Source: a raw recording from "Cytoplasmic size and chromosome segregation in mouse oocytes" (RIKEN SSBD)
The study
The authors artificially decrease or increase the amount of cytoplasm in mouse oocytes, film them and controls through meiosis I, and test whether cytoplasmic size affects the acentrosomal spindle and chromosome segregation.

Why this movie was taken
It is one of many raw live recordings in this collection, made to compare oocytes with halved, doubled or control cytoplasm. The file name points to Figure 1C, but which of the three this oocyte is was not recorded, nor was the meiotic stage at the first frame. Left panel: confocal fluorescence, a maximum projection of 11 planes 4 µm apart, so depth is lost. The archive names no markers: green (EGFP channel) is probably spindle microtubules and magenta (mCherry channel) probably chromosomes, both inferred. Right panel: transmitted light, middle plane only. Field 53 µm, 0.119 µm per pixel, so the whole oocyte may not be in view. 200 frames, about 5.04 min apart, 0 to 1003 min; 21 frames are missing and black. Jumps of the whole field are probably the microscope re-centring. Images are smoothed, gamma 0.8, with fixed contrast per channel; a weak channel can show mostly background. Bleaching is uncorrected.

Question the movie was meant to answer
How do the spindle and chromosomes behave over time in this oocyte, and does that depend on cytoplasmic size?

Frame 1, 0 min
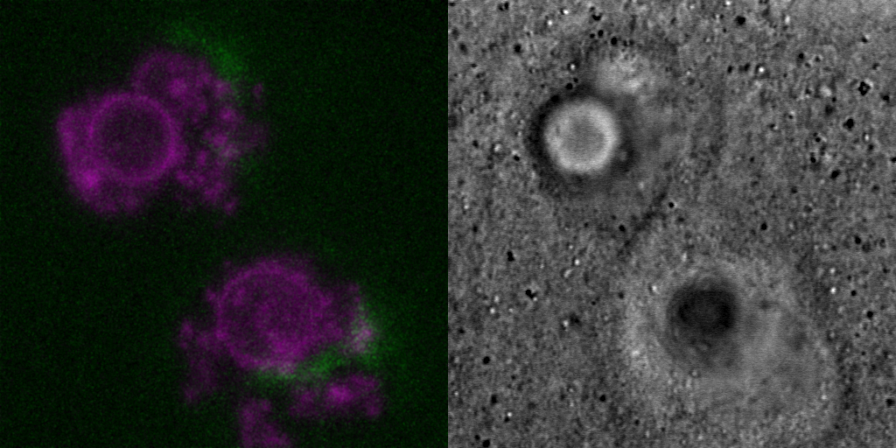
A fully grown mouse oocyte waits in prophase I with its chromosomes inside a large nucleus, the germinal vesicle. At meiotic resumption the envelope breaks down and the chromosomes condense. With no centrosomes, many microtubule-organising centres and chromosome-driven assembly then build a spindle that becomes bipolar, aligns the bivalents and moves to the cortex for polar body extrusion. The experiment asks whether cytoplasmic volume changes spindle assembly and segregation accuracy.

This cell is at or near germinal vesicle breakdown, with no spindle yet. Two nuclear regions sit about 26 µm apart in granular cytoplasm with no clear membrane between them. This suggests two oocytes fused into one doubled cell, each contributing a nucleus, although the cell edges lie outside the field. In each, the presumed chromosome marker rings a large nucleolus about 11–13 µm wide, with separate clumps beyond it, so the chromatin is probably condensing and has not yet left the nucleolus. In transmitted light the lower nucleus is still a smooth region about 25 µm across that excludes granules; the upper boundary is fainter. The presumed microtubule signal forms weak patches along one side of each nucleus, probably perinuclear organising centres. Whether either envelope has opened cannot be settled from this frame.

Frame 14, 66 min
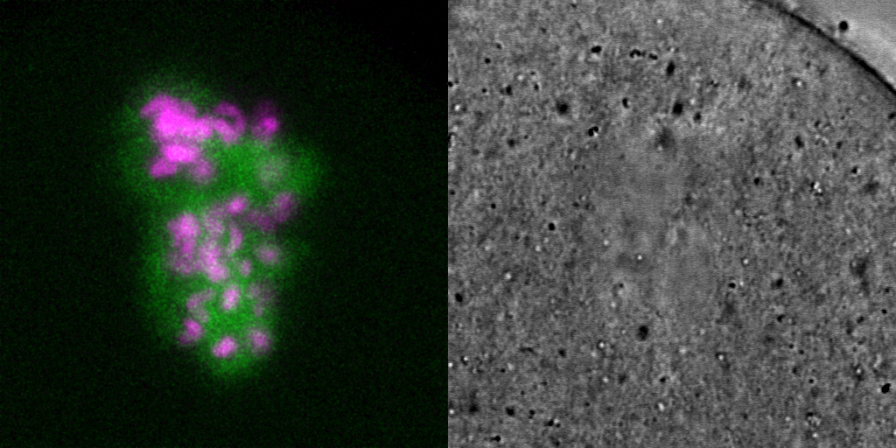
Both nuclei break down almost together, and their chromosomes begin to share one microtubule mass. The nucleolar rings and smooth nuclear region persist to 20 min, so the envelopes were probably still intact at the start. By 30 min the nucleoli are gone and the chromatin has collapsed into brighter, compact strands, placing breakdown between 20 and 30 min. This synchrony fits a shared cytoplasm in which CDK1 activity rises for both nuclei, supporting the fused-oocyte reading; no membrane separates the two sets.

Microtubules build up only afterwards, clearly by 45 min and strongly by 66 min, probably driven by Ran-GTP around chromosomes and by organising centres released from the nuclear surface. The two assemblies draw together and merge into one mass roughly 36 by 23 µm, with no clear poles. Individual condensed bodies, probably bivalents, now resolve in the lower set, while many in the upper set remain clumped. None are aligned, so this is early prometaphase.

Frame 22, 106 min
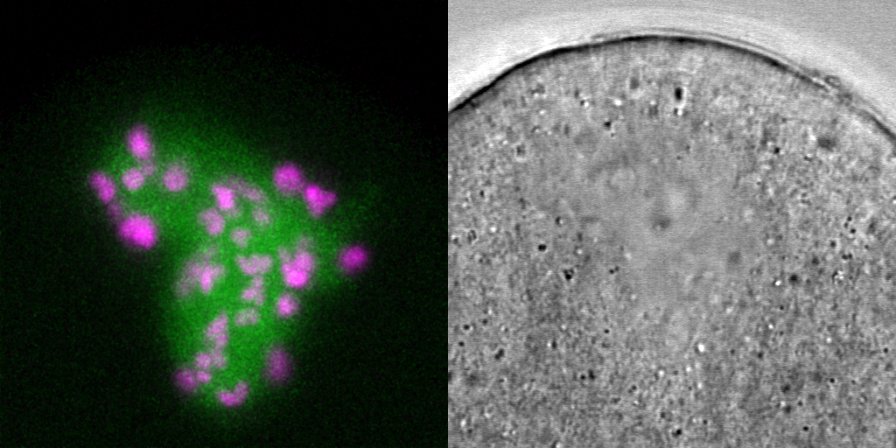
The two chromosome sets are being sorted within one microtubule network that has not yet become a bipolar spindle. By 81 to 91 min the network is T-shaped, with a column around the lower set and a broad arm through the upper set, so the merger at 66 min joined two assemblies without giving them a common axis. Along the column, chromosomes line both edges and leave a chromosome-poor core, much like control mouse oocytes, where chromosomes move to the surface of the microtubule ball before aligning. Chromokinesins and early kinetochore contacts probably push and pull them there.

The upper clump meanwhile loosens into separate bodies, probably bivalents. By 106 min the T has compacted into a broad wedge, perhaps as motors crosslink and gather the microtubules. Several chromosomes remain at its outer corners and no metaphase plate exists; those over the centre may lie on its surface in this projection. The cell edge enters more of the field, but its distance from the mass hardly changes, giving no evidence of migration.

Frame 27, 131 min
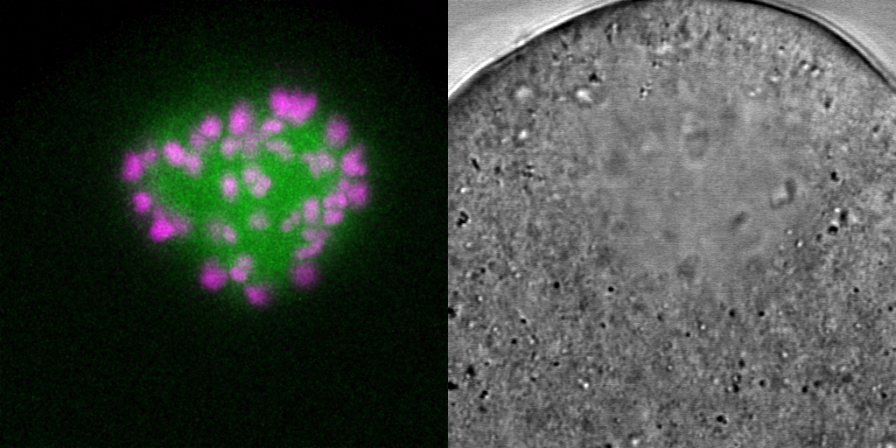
The two chromosome sets now share one rounded microtubule ball, so the wedge has lost its last trace of two origins. The former column draws in toward the arm: its tip moves about 7 µm nearer the upper cell edge, mostly by 121 min, and the shape then rounds more slowly, to about 29 by 26 µm. Crosslinking motors such as HSET and dynein probably gather the microtubules inward, though net microtubule loss at the tip could contribute. The granule-free zone in transmitted light rounds with it, presumably because the network excludes organelles.

Chromosomes spread along the outline, leaving a more open centre; those seen over it may lie on the upper or lower surface. This resembles the ball-surface arrangement in control oocytes, but at least three dozen bodies are resolvable, close to the 40 bivalents expected from two nuclei and strong support for fusion. There are still no poles or plate, and the ball's near side stays about 11 µm from the cortex, so neither bipolarisation nor migration is visible.

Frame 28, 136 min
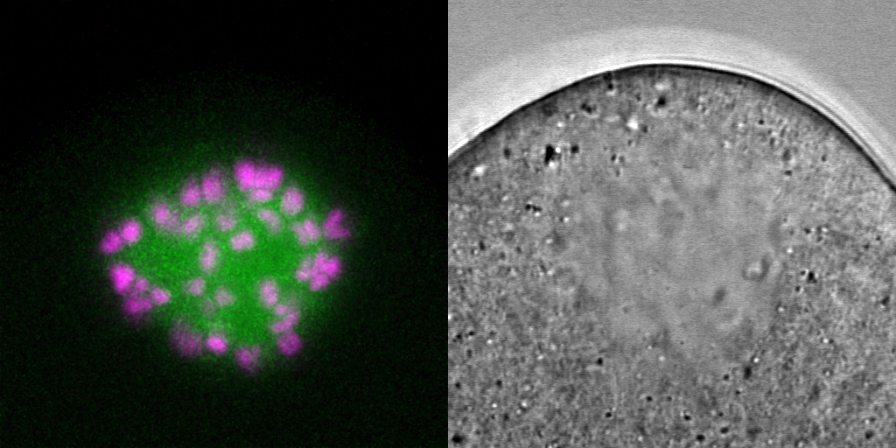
The microtubule ball keeps its size and unpolarised state, while chromosomes keep making small, local moves over its surface. Cell edge and ball shift together by about 8 µm, which is probably stage re-centring. Their separation stays near 11 µm, so the assembly has not migrated.

Within the ball, the bodies strung along one flank draw into a tight cluster and a smaller group nearer the lower end, leaving a wider chromosome-poor area beside them. Most others, including those over the centre, keep roughly the same neighbours. Such regrouping probably reflects bivalents sliding along microtubules through chromokinesins and brief kinetochore contacts, although in this projection bodies at different depths can overlap and look clustered. The outline may have turned a few degrees, too little to separate from rotation of the whole oocyte. No plate or focused pole has appeared, so this remains the ball stage of prometaphase.

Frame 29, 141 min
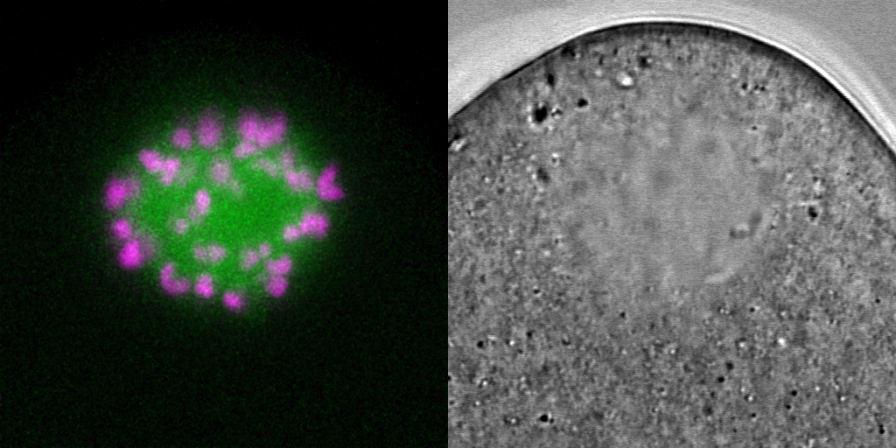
The microtubule ball becomes a smoother, slightly more compact oval, and the chromosomes form a more complete shell around a clearer microtubule-rich core. Measured against the cell edge, the near side of the ball stays about 11 µm from the cortex while the far end draws in by roughly 1 µm. The lower taper and the matching bulge in the granule-free zone fade, so this looks like the tail of the same compaction, probably still driven by crosslinking motors, although a small rotation could also contribute.

Most bodies along the outline keep their order. A bivalent that lay over the core at 136 min is no longer distinct there, leaving the centre on that side open. It may have slid outward, as chromokinesins would favour, or moved in depth and dimmed between the 4 µm planes. Several bodies also look paired or curved, but overlap could explain this. No focused pole, plate or migration has appeared, so the oocyte remains in ball-stage prometaphase.

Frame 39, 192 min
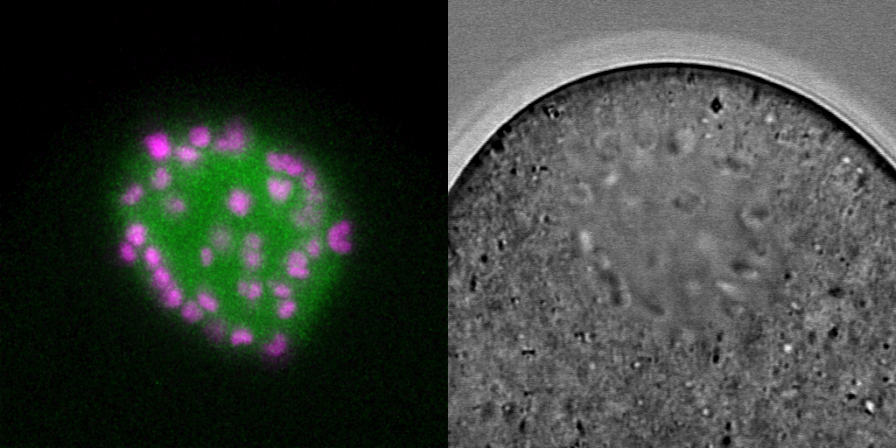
The ball rounds and then takes a lopsided oval shape, perhaps the first sign of bipolarisation. From about 27 by 24 µm it becomes nearly circular by 161–176 min. By 192 min one flank has straightened, with bivalents lined along it, and the outline spans roughly 30 by 25 µm on an oblique axis, so the elongation is slight. In other mouse oocytes, kinesin-5 slides antiparallel microtubules apart and stretches a spherical array into a bipolar one (PMC12457643), which could be starting here. Rotation of an already uneven ball could also contribute; neither end is yet a clear pole.

The bivalents spread into a more even shell and many resolve as separate bodies, consistent with chromokinesins and brief kinetochore contacts repositioning them. Others lie over the interior in projection, and one curved bivalent stays outlying at the flank, so there is no plate.

The gap to the cortex narrows from about 10 to 7 µm, mostly by 176 min. The far side does not follow, which indicates reshaping more than migration of the whole assembly.

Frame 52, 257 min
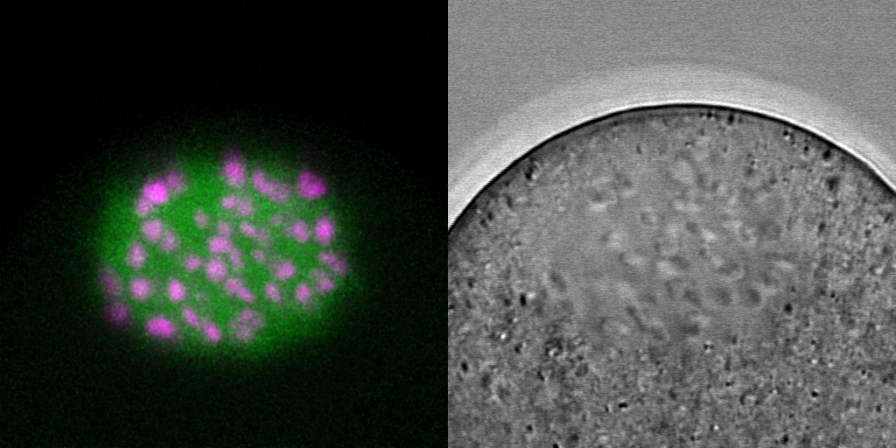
The oocyte is still in ball-stage prometaphase, but the shell of chromosomes around an open core is breaking up as the assembly changes shape. Bivalents stay mainly along the outline until 222 min. From 237 min many small, separate bodies lie over the former core, about 40 in all, matching two genomes. They may be moving inward or gathering toward a broad belt around the ball, as control oocytes do before forming a plate. Rotation that brings the shell's upper and lower faces into view would look similar in this projection.

The straight flank lasts to about 222 min, then rounds away, so the lopsided axis at 192 min was probably not a lasting spindle axis. The far side draws about 5 µm nearer the cortex while the near gap stays around 6 µm, leaving an oval about 30 by 25 µm parallel to the cortex. This is mostly flattening or rotation, not clear migration. Microtubules now extend beyond the chromosomes on one side and along the lower edge, perhaps early pole territory, but neither region is focused.

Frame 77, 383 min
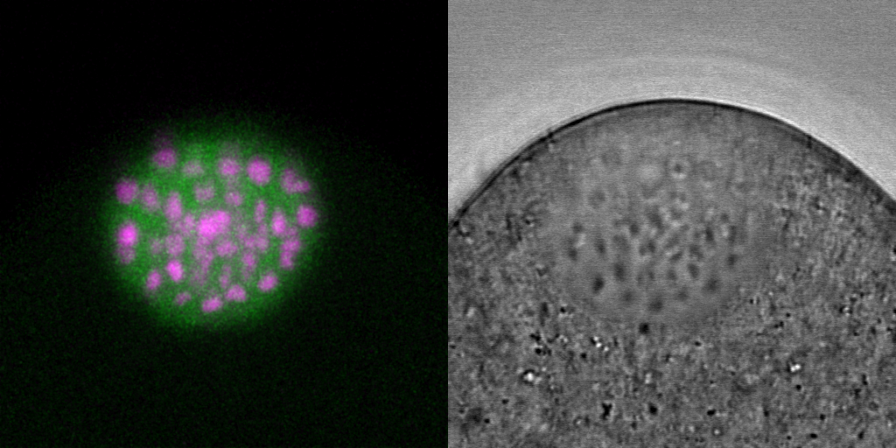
The oocyte moves beyond the ball stage: its microtubules form a broad bipolar spindle, and most bivalents gather into a belt across it. Chromosome-poor microtubule caps flank the chromosomes on opposite sides by 272–282 min, supporting the early-pole reading at 257 min, and the spindle is then about 31 by 25 µm. By 307–312 min the belt is a compact oblique band, with many bivalents elongated along the cap-to-cap axis, as expected if kinetochores are gaining opposite attachments and pulling. Kinesin-5 sliding probably separated the poles, which remain wide and unfocused. At 343 min one bivalent lies in a cap and several sit off the band's end, so alignment is incomplete.

From 363 min the outline becomes nearly round, about 26 by 23 µm, and the bivalents fan out into a disc. The spindle has probably tilted toward end-on view; many bivalents sharp together in the single transmitted-light plane favour this over dispersal, which is not excluded.

The near side now lies about 4 µm from the cortex, down from 6 µm at 257 min, and the far side follows by about 3.5 µm. Tilt explains part of this, but both sides approaching is what a slow drift of the whole spindle toward the cortex would also give. No anaphase is visible.

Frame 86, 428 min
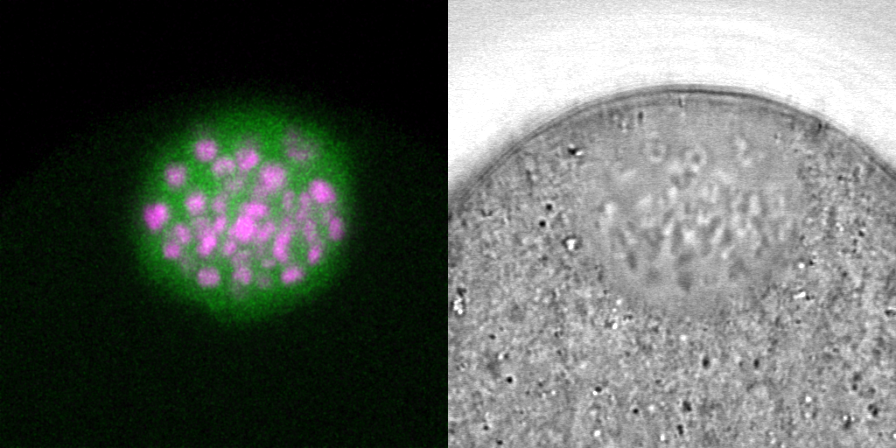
The oocyte keeps its broad bipolar spindle, which rocks into a more side-on view and back. By 393 to 403 min the chromosome disc narrows into a thick belt between two wide microtubule caps, and by 413 min it opens into a disc again, still about 24 µm across. Such a quick, reversible change, with the outline staying near 26 µm, supports tilting over dispersal at 383 min. Cytoplasmic actin flows could turn the spindle, or the whole oocyte may roll.

Many bivalents in the belt are elongated roughly from cap to cap, then look rounder once the disc opens. This suggests kinetochores on opposite sides are stretching them, seen nearly end-on afterwards. Two or three bivalents stayed off the belt's cortex-facing corner through 403 min, so alignment was incomplete then; the end-on view now hides whether they have joined. The spindle stays close beneath the cortex, with no anaphase.

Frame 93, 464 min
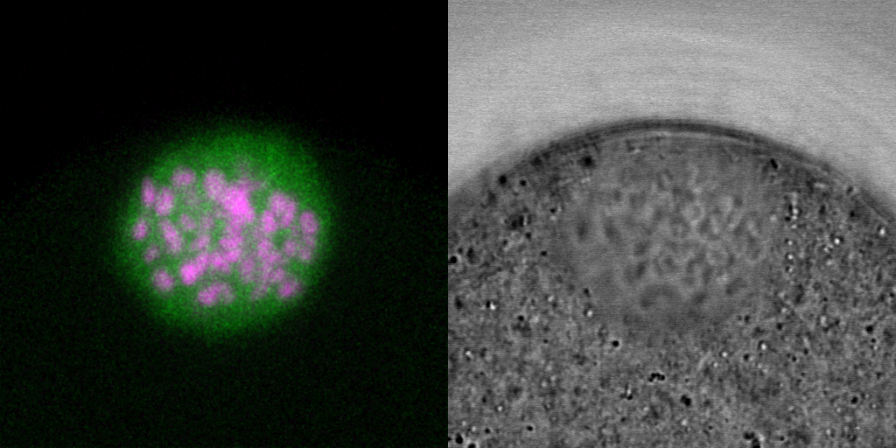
The oocyte keeps its broad bipolar spindle in late prometaphase, and the spindle comes to lie almost against the cortex while it rocks through a second tilt. The gap between the spindle and the cell edge closes from about 3 µm at 428–433 min to about 1.5–2 µm by 444–464 min. The chromosomes and the far side draw about 2 µm nearer as well, with little change in spindle size, so this is movement toward the cortex more than reshaping, although rolling of the cell could contribute. In other mouse oocytes, short actin filaments nucleated by formin-2 around the spindle push it to the cortex (PMC6959240).

The chromosome disc narrows to a belt about 15 µm thick by 444 min, between a cap facing the cortex and one facing the cell interior. By 454 min this belt and its caps have turned obliquely; by 464 min the bivalents fan out again, though one side still shows a chromosome-poor cap. Reorientation again explains this better than repeated scattering and re-alignment.

The more side-on views show that alignment was still incomplete: a faint pair of bodies lies off the belt in the cortex-facing cap through 444 min. They fade by 454 min, so they may have joined the belt or moved behind it. The poles remain wide and there is no anaphase. Kinetochores lacking stable attachments may be keeping the spindle checkpoint active.

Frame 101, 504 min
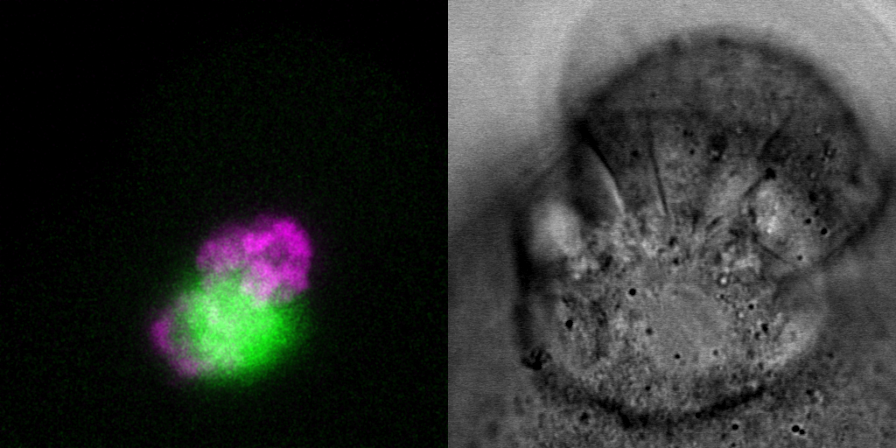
The oocyte enters anaphase I and begins extruding a polar body. About 40 compact bivalents persist to 474 min; by 479 min many more, smaller, rod-like bodies fill a spindle that has lengthened from about 28 to 32 µm, so separase has probably cleaved arm cohesin and split the homologues within about 5 minutes. By 489 min two chromosome sets sit about 15 µm apart around a dense microtubule midzone, then 18 µm at 494 min and 21 µm at 499 min as each set compacts. Kinesin-5 sliding and PRC1 bundling probably build and lengthen this central spindle.

The cortex bulges from 479 min and takes in the outer set. The spindle already lay against the cortex, and in other mouse oocytes the fall in CDK1 activity at anaphase triggers actin polymerisation that drives the spindle into the cortex and makes it protrude (PMC6168559). Folds then converge on the midzone, as expected for an ingressing actomyosin furrow, though abscission is not shown. The bulge grows large, perhaps because a wide, two-genome spindle sets a wide furrow. At 504 min the sets look closer, probably through tilt.

If the checkpoint was still active at 464 min, it was satisfied or overridden within about 15 minutes. Overlap prevents judging segregation errors.

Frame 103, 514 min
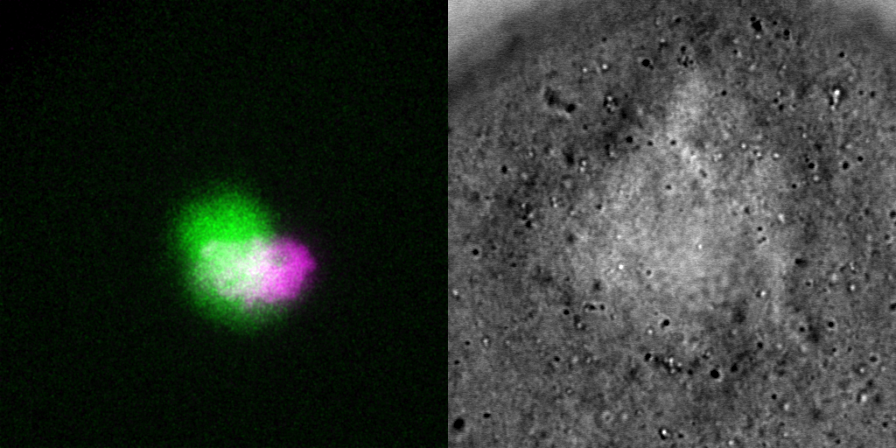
The oocyte is still in late anaphase or telophase I, with a dense microtubule array against compact chromatin, but its division can no longer be followed side-on. The large outer chromosome set of 504 min fades almost completely by 509 min, while a compact mass about 13 by 8 µm remains, largely over the microtubules by 514 min. Bleaching could not act so fast. More probably the oocyte rolled or the focus shifted, putting one set outside the imaged depth or behind the other.

The bulge contour and one fold persist at 509 min, then give way to continuous granular cytoplasm by 514 min, which fits a plane now passing through the oocyte body. Furrow regression, which would return both sets to one cytoplasm, could look similar, so my reading of polar body extrusion at 504 min stays provisional.

Microtubules now form two lobes, one nearly chromosome-free and probably midzone, although an early meiosis II array is possible.

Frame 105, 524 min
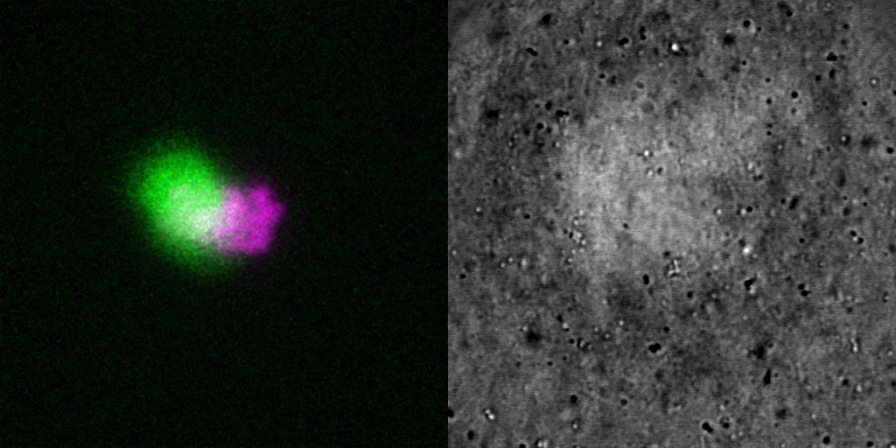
The oocyte remains in late anaphase or telophase I, with its microtubules settling into a single compact array beside and over chromatin that stays condensed. The two microtubule lobes of 514 min are still distinct at 519 min, then blend by 524 min into one oblique oval about 18 by 12 µm. This could be a central spindle being bundled by PRC1 and squeezed by the furrow, but a small tilt could hide the notch between lobes equally well.

The chromatin keeps its span of about 14 µm. Its part outside the microtubules develops a knobbly edge, probably chromosomes packed together without decondensing, as expected in oocytes that pass to meiosis II without rebuilding an interphase nucleus. The part over the array may be the second set overlapping in projection, so my 514 min suggestion that one set lay outside the imaged depth is less secure.

No furrow is visible in this plane, so neither polar body completion nor furrow regression can be confirmed.

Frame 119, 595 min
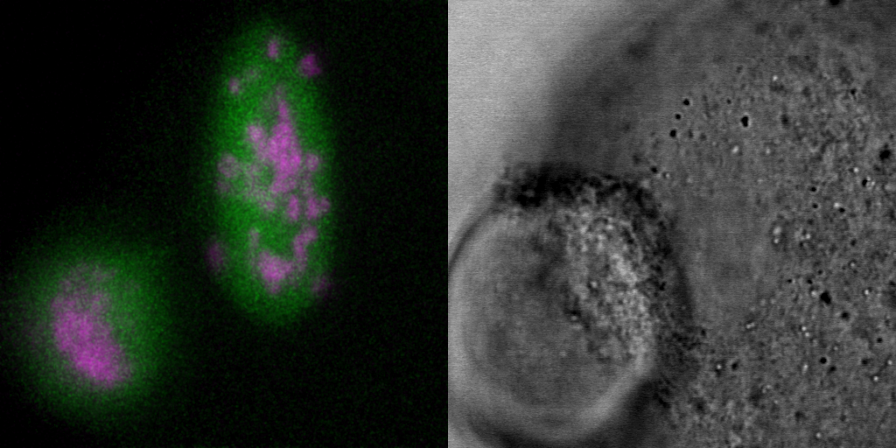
The oocyte completes visible polar body formation and builds a meiosis II spindle around its retained chromosomes. By 549 min the central spindle narrows where it meets them, and by 559 min it has a dense spot about 3 µm wide, probably a midbody squeezed by the actomyosin furrow. A thin microtubule strand still joins the two sides at 575–580 min and is faint by 585 min, so abscission is late and remains unproven. A faint second chromosome set lies beyond the microtubules at 549 min, restoring the view that it was outside the imaged depth, and the later polar body makes furrow regression unlikely. This body is large, about 28 µm across, with compact chromatin in diffuse microtubule signal.

The retained chromosomes loosen without forming a nucleus, as expected if CDK1 activity rises again. By 575 min they have separated within a new microtubule array, with one small body set apart on the side facing the strand, perhaps a chromosome lagging near the old midzone. The array lengthens from about 28 to 36 µm between 585 and 595 min, perhaps partly through tilt. Chromosomes lie along its length and several at its edges, so alignment is incomplete, probably prometaphase II. Whether its long axis joins two poles or marks an unusually wide spindle remains unclear.

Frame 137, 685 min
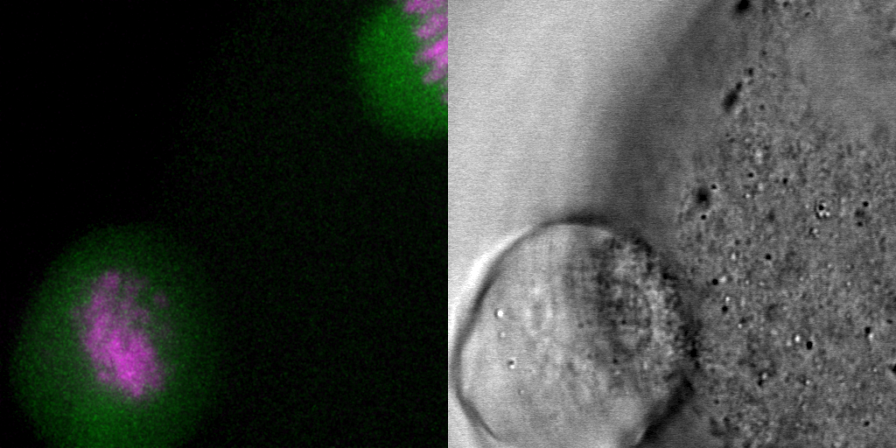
The oocyte reaches metaphase II: its elongated array becomes a broad bipolar spindle, and its chromosomes gather into a plate. By 610 min the array is shorter and wider, about 30 by 19 µm, with several chromosomes still outlying. By 625 min most form a belt across the short axis, with wide microtubule caps on both sides, so the long axis at 595 min probably did join two poles. The belt then tightens quickly, from about 10 µm thick at 620–625 min to about 7 µm and nearly straight at 630–640 min. It looks looser, about 11 µm, at 645 min and is back to 7 µm by 655 min, which fits brief tilt or chromosome oscillation. It is finely striated along the spindle axis, as expected when sister kinetochores are pulled to opposite poles. Bipolar order thus takes well under an hour, and in other work mouse meiosis II spindles also bipolarise faster than meiosis I spindles (PMC7253481).

The plate also separates from the polar body chromatin, from roughly 30 to 50 µm by 655 min. The spindle may slide along the cortex on actin flows, but rolling or polar body displacement could contribute.

The polar body chromatin stays compact without building a distinct spindle. No anaphase II is visible, consistent with the EMI2-dependent arrest of mouse eggs, although the spindle is largely outside the field by 685 min.

